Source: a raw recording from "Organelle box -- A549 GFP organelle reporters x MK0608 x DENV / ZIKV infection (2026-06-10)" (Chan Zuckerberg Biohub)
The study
Live A549 human lung adenocarcinoma cells carry one GFP organelle marker and one mCherry virus reporter. Wells are uninfected or infected with the virus matching the reporter (dengue or Zika), with MK-0608, described as an inhibitor of viral genome replication, or its solvent DMSO.

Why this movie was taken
It is one of 16 fields of the Zika plus MK-0608 (30 uM) condition, well D4; the comparisons are Zika with DMSO and uninfected cells with either treatment. Top left: GFP-SEC61B (endoplasmic reticulum), maximum projection that may not span the whole cell depth. Top right: label-free phase, one plane. Bottom left: mCherry pAL17, a ZIKV translocation sensor; from general knowledge, such sensors are anchored in the endoplasmic reticulum and move to the nucleus when cut by the viral protease. Bottom right: merge, GFP green, mCherry magenta. Spinning-disk confocal, 0.352 µm per pixel, 4 frames at 0, 6, 12 and 18 h after the first frame; filming began a few hours after virus addition, exact time and dose not given. Contrast is fixed, gamma 0.7; bright parts can saturate. Bleaching, drift and focus are uncorrected. Cells can move, divide or detach unseen between frames. Fields of one well may overlap and are not independent replicates.

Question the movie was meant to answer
In Zika-exposed cells given MK-0608, do the sensor's location and the endoplasmic reticulum's appearance change over 18 h, and in which cells, if any?

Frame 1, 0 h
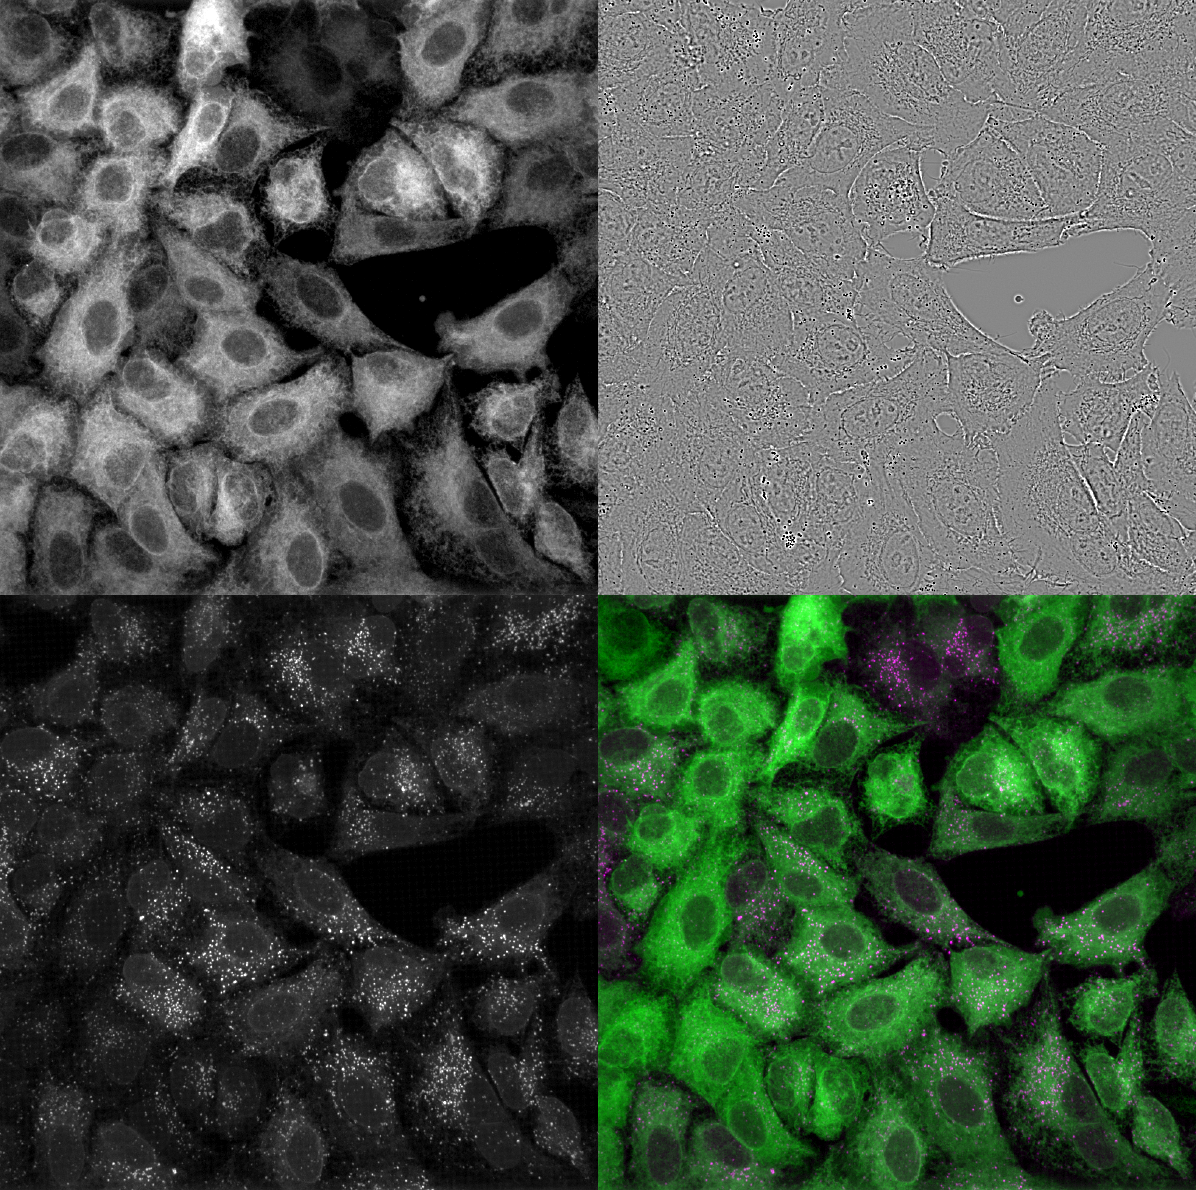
These A549 cells form a nearly confluent epithelial sheet, and their endoplasmic reticulum (ER) is where Zika virus would translate its polyprotein, process it with the NS2B-NS3 protease and, in other studies, remodel membranes into replication compartments. The sensor should report that protease: uncut, it stays tethered to the ER; cut, its mCherry part enters the nucleus. MK-0608, known as a nucleoside analogue that stops the viral polymerase, should leave only the incoming genomes to be translated, probably too little protease to shift much sensor. The test is whether any cell escapes that block.

At this point no cell shows clear sensor translocation or obvious ER collapse. SEC61B marks nuclear rims and a network reaching the cell edges, dense around the nucleus in the thicker, more compact cells. Its level varies widely; one group of cells has almost none yet carries plenty of sensor, so the two reporters are expressed independently. mCherry sits mostly in cytoplasmic puncta rather than a smooth ER pattern; these are probably lysosomes holding degraded sensor, since mCherry stays fluorescent there (PMC3931630). Several nuclei already hold a faint mCherry haze. Uninfected cells show the same puncta and haze, so viral cleavage is not needed to explain either; free mCherry, which can reach nuclei without any virus (PMC13399571), or out-of-focus signal would do. A rise above this baseline is what will matter.

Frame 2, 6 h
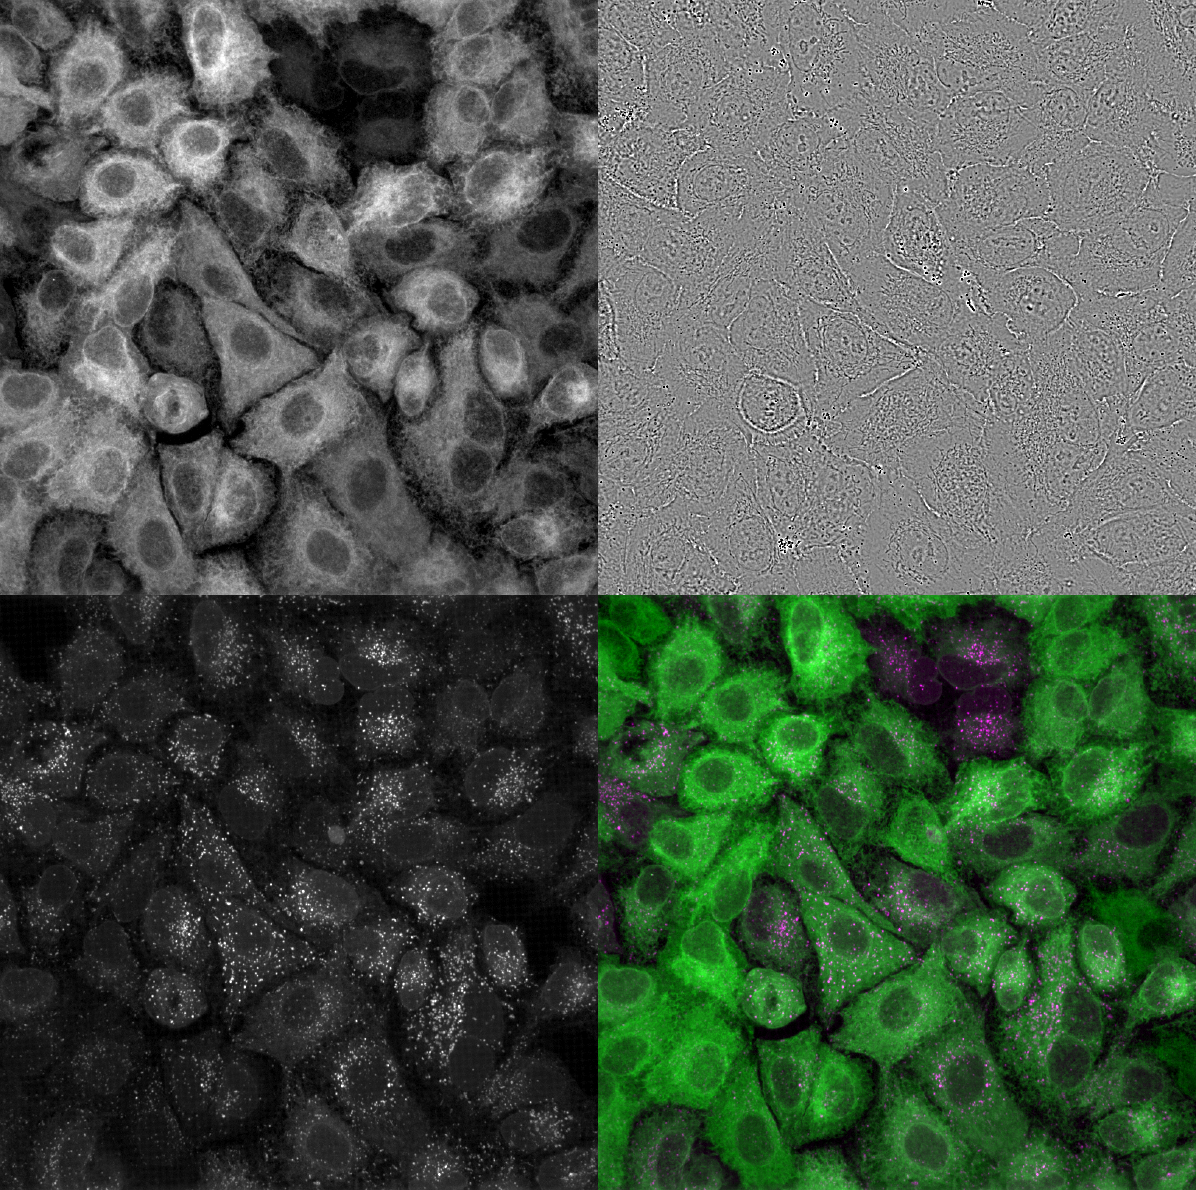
The infected, drug-treated sheet is behaving like a healthy epithelium, with no clear sign that viral protease is building up. Cells have spread or migrated into the large gap and closed it, while the SEC61B-poor cells have spaced apart. One cell has rounded up, with SEC61B and mCherry both excluded from a small central area. It is probably in mitosis, with chromosomes displacing the ER, though rounding before detachment is possible.

The sensor remains mainly in cytoplasmic puncta, clustered beside the nucleus in several cells, and the nuclear haze does not rise clearly above its starting level. One compact, smooth mCherry body is smaller than its neighbours' nuclei; it is more likely an aggregate or engulfed debris than translocation. SEC61B still outlines nuclear rims and peripheral networks. This fits MK-0608 blocking replication, but cells that never took up virus, or protease still below detection, would look the same. A cell at the former gap's edge has SEC61B but almost no sensor, so it cannot report either way.

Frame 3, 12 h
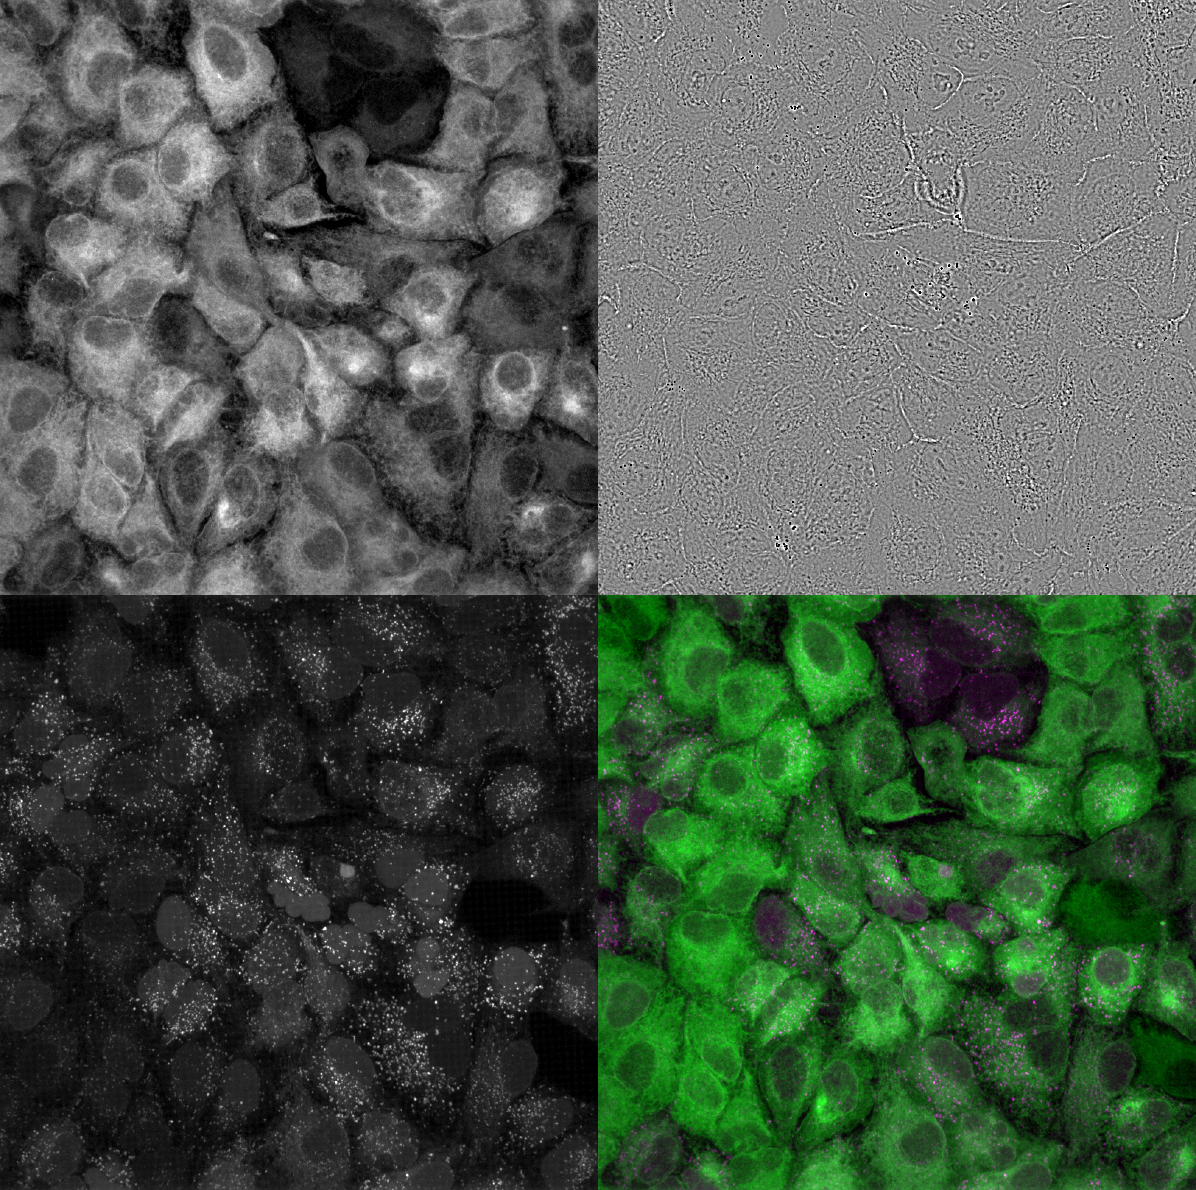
A subset of cells has probably begun cutting the sensor despite MK-0608. Smooth mCherry now fills several nuclei in the centre of the sheet, including an oval nucleus about 1.5 times brighter than at 6 h, a cluster of lobed ones and one ringed by SEC61B. A small group near the edge of the field has also begun; one nucleus there has nearly doubled. In the oval nucleus mCherry is brighter than in the surrounding cytoplasm while SEC61B is darker, so overlying ER is a poor explanation there. If this is cleavage, enough viral protein was made before or through the block. Crowding alone is a weak alternative, because equally dense uninfected cells do not fill their nuclei this way.

Some central cells also gather SEC61B into a dense patch beside the nucleus, as expected of flavivirus-remodelled ER, but a few cells had such patches earlier and crowding can produce them. Many others keep dim nuclei and an open ER network, including a puncta-rich cell with two nuclei, so the response is uneven.

A closely paired couple of cells now sits where the rounded cell was, supporting division, and their nuclei are among those with raised mCherry. Another cell, beside the SEC61B-poor group, has rounded up with a small ER-poor centre and may be entering mitosis or about to detach. The compact mCherry body persists, more like an inclusion than translocation.

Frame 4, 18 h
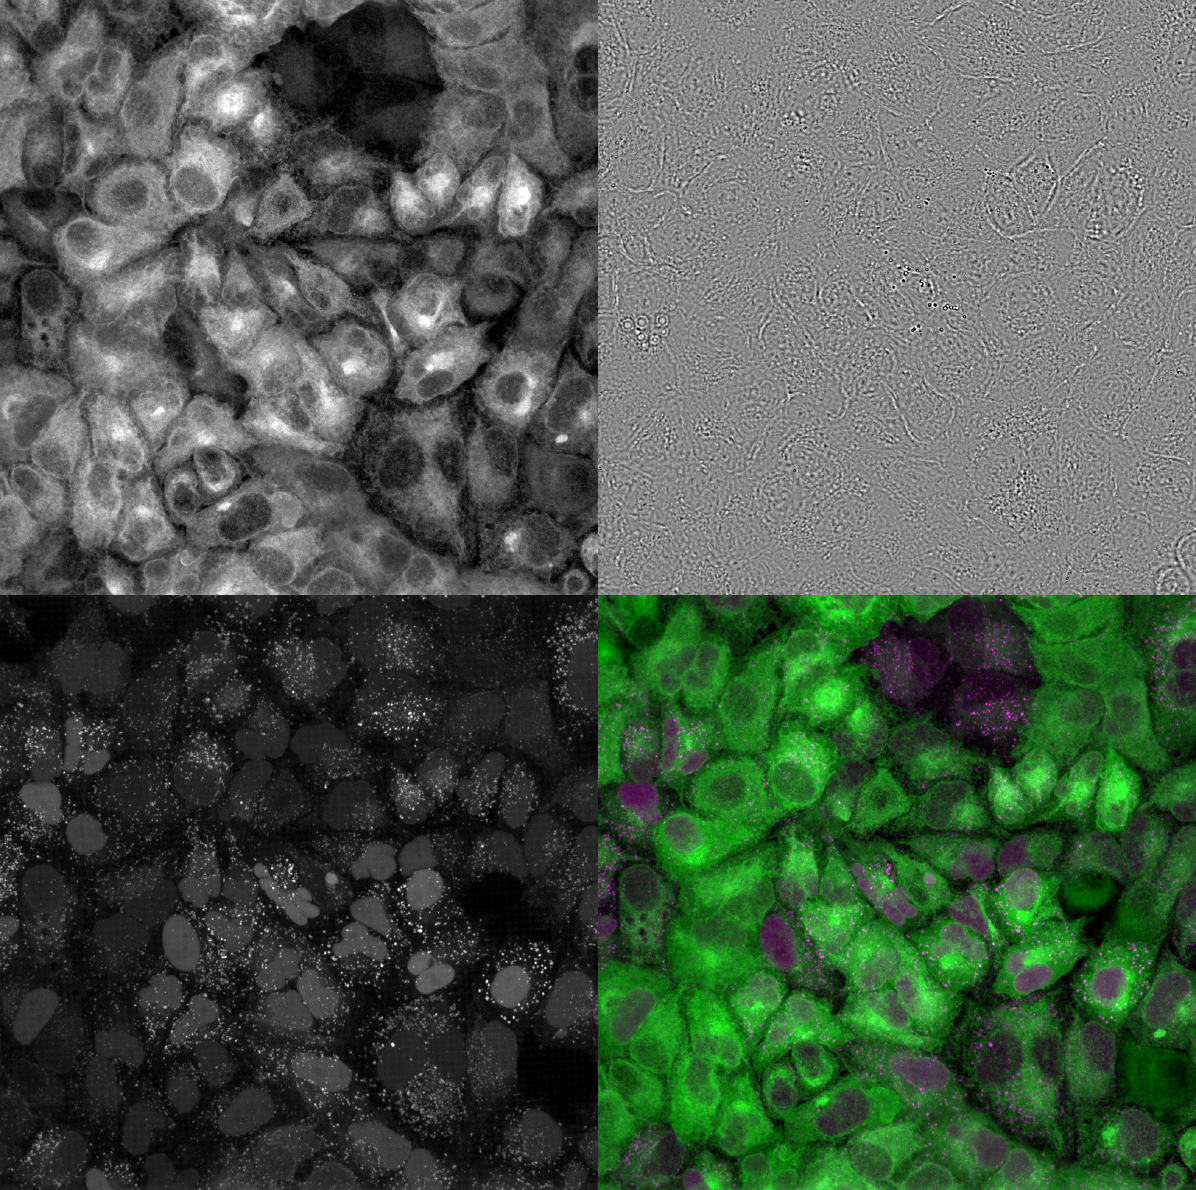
Sensor cleavage has probably advanced and spread to more cells, so MK-0608 has not fully silenced Zika here. The cell whose ER rings its nucleus was already among the brighter ones at 12 h; its nuclear mCherry has now risen about 1.7-fold while SEC61B stays lower inside the nucleus than around it, as expected if freed reporter is imported. The oval and lobed central nuclei have each brightened about 1.6-fold, those near the edge of the field have brightened too, and others have joined, so about 20 or more nuclei now stand out.

More central cells now pack SEC61B beside nuclei that look indented or lobed, consistent with viral ER remodelling. The link is loose: some cells with dense ER have nuclei only slightly above the haze, including four compact cells where two broader ones sat, probably daughters of two divisions, whose thickness alone could brighten the ER. Uninfected wells contain similar compact cells with dense ER and no nuclear filling. The SEC61B-poor group and the puncta-rich binucleate cell still show little nuclear gain.

The sheet remains confluent, without widespread death. Uninfected cells, with or without the drug, do not fill their nuclei over the same 18 h, so ageing and crowding do not mimic the change. A Zika field given only DMSO reached a similar number of filled nuclei by 12 h and more by 18 h, so the drug appears to have delayed infection by roughly one frame interval, though only one such field was compared.

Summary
Zika makes its proteins at the ER, and the sensor reports its protease by releasing mCherry from the ER into the nucleus. MK-0608 should limit this by blocking genome replication. At 0 h, mCherry sat mainly in cytoplasmic puncta, probably lysosomes holding degraded sensor, over a faint nuclear haze that uninfected cells share, while SEC61B outlined nuclear rims and reticular ER. By 6 h the cells had closed a large gap and one had rounded up, probably to divide, with no nuclear gain. By 12 h a subset of mostly central cells, with a few near the edge of the field, had smoother mCherry about 1.5 to 2 times above the haze, and some cells held dense ER beside the nucleus. By 18 h the followed nuclei had brightened a further 1.6 to 1.7-fold, about 20 or more stood out, and dense juxtanuclear ER was commoner. Sensor cleavage is the likeliest cause. The sheet stayed confluent without widespread death, so these changes developed in largely intact cells.

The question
Yes, both change, but only in some cells. Nuclear mCherry is at baseline at 0 and 6 h, rises in a subset at 12 h, and is stronger and more widespread at 18 h. The oval nucleus and the cell whose ER rings its nucleus are the clearest cases; the SEC61B-poor group and the puncta-rich binucleate cell change little. A second field of the same well follows the same course. Three uninfected fields, two with the drug and one with DMSO, show no such rise, and their dense ER becomes scarcer over time, so drug, ageing and crowding do not explain the overall pattern. Even so, dense ER matches nuclear mCherry only loosely from cell to cell. In one Zika field with DMSO, a few nuclei and dense ER patches appeared by 6 h and many nuclei were filled by 12 h. MK-0608 therefore seems to delay infection by roughly 6 h rather than stop it. This is tentative: only one DMSO field was compared, infection is not independently marked, and frames are 6 h apart. In Vero cells the same compound halved Zika replication at about 10 µM and antigen at about 6 µM, and 11 µM almost completely blocked antigen (PMC4862633), so breakthrough at 30 µM is notable and may depend on cell type, dose or timing.

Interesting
1. Several mCherry-positive nuclei become lobed or indented against dense SEC61B (12 and 18 h). The DMSO Zika field shows deeper lobing around larger ER masses. Virus-remodelled ER and the filament cage that Zika builds around it (PMC11891074) may press on the nucleus. Low to moderate confidence, since uninfected wells also contain some lobed nuclei, even in the first frame. Test: stain lamin, vimentin, double-stranded RNA and NS3, and compare with uninfected cells at equal density.

2. At 18 h one cell near the edge of the field has round SEC61B-free holes beside its nucleus, matched by ring-like bodies in phase. These could be vacuoles or lipid droplets. Zika can cause ER-derived vacuoles (PMC6971992), but this nucleus stays at baseline mCherry and an uninfected cell in another well also carries large vacuoles, so a viral cause is doubtful. Test: lipid, lysosome and viral antigen stains, with frequent imaging.

3. Neighbouring cells respond very differently. The puncta-rich binucleate cell holds abundant mCherry yet gains little in its nuclei. It may be uninfected, or its sensor may be mostly degraded. Low confidence. Test: stain viral RNA and NS3 per cell, and measure intact and cleaved sensor by blot.

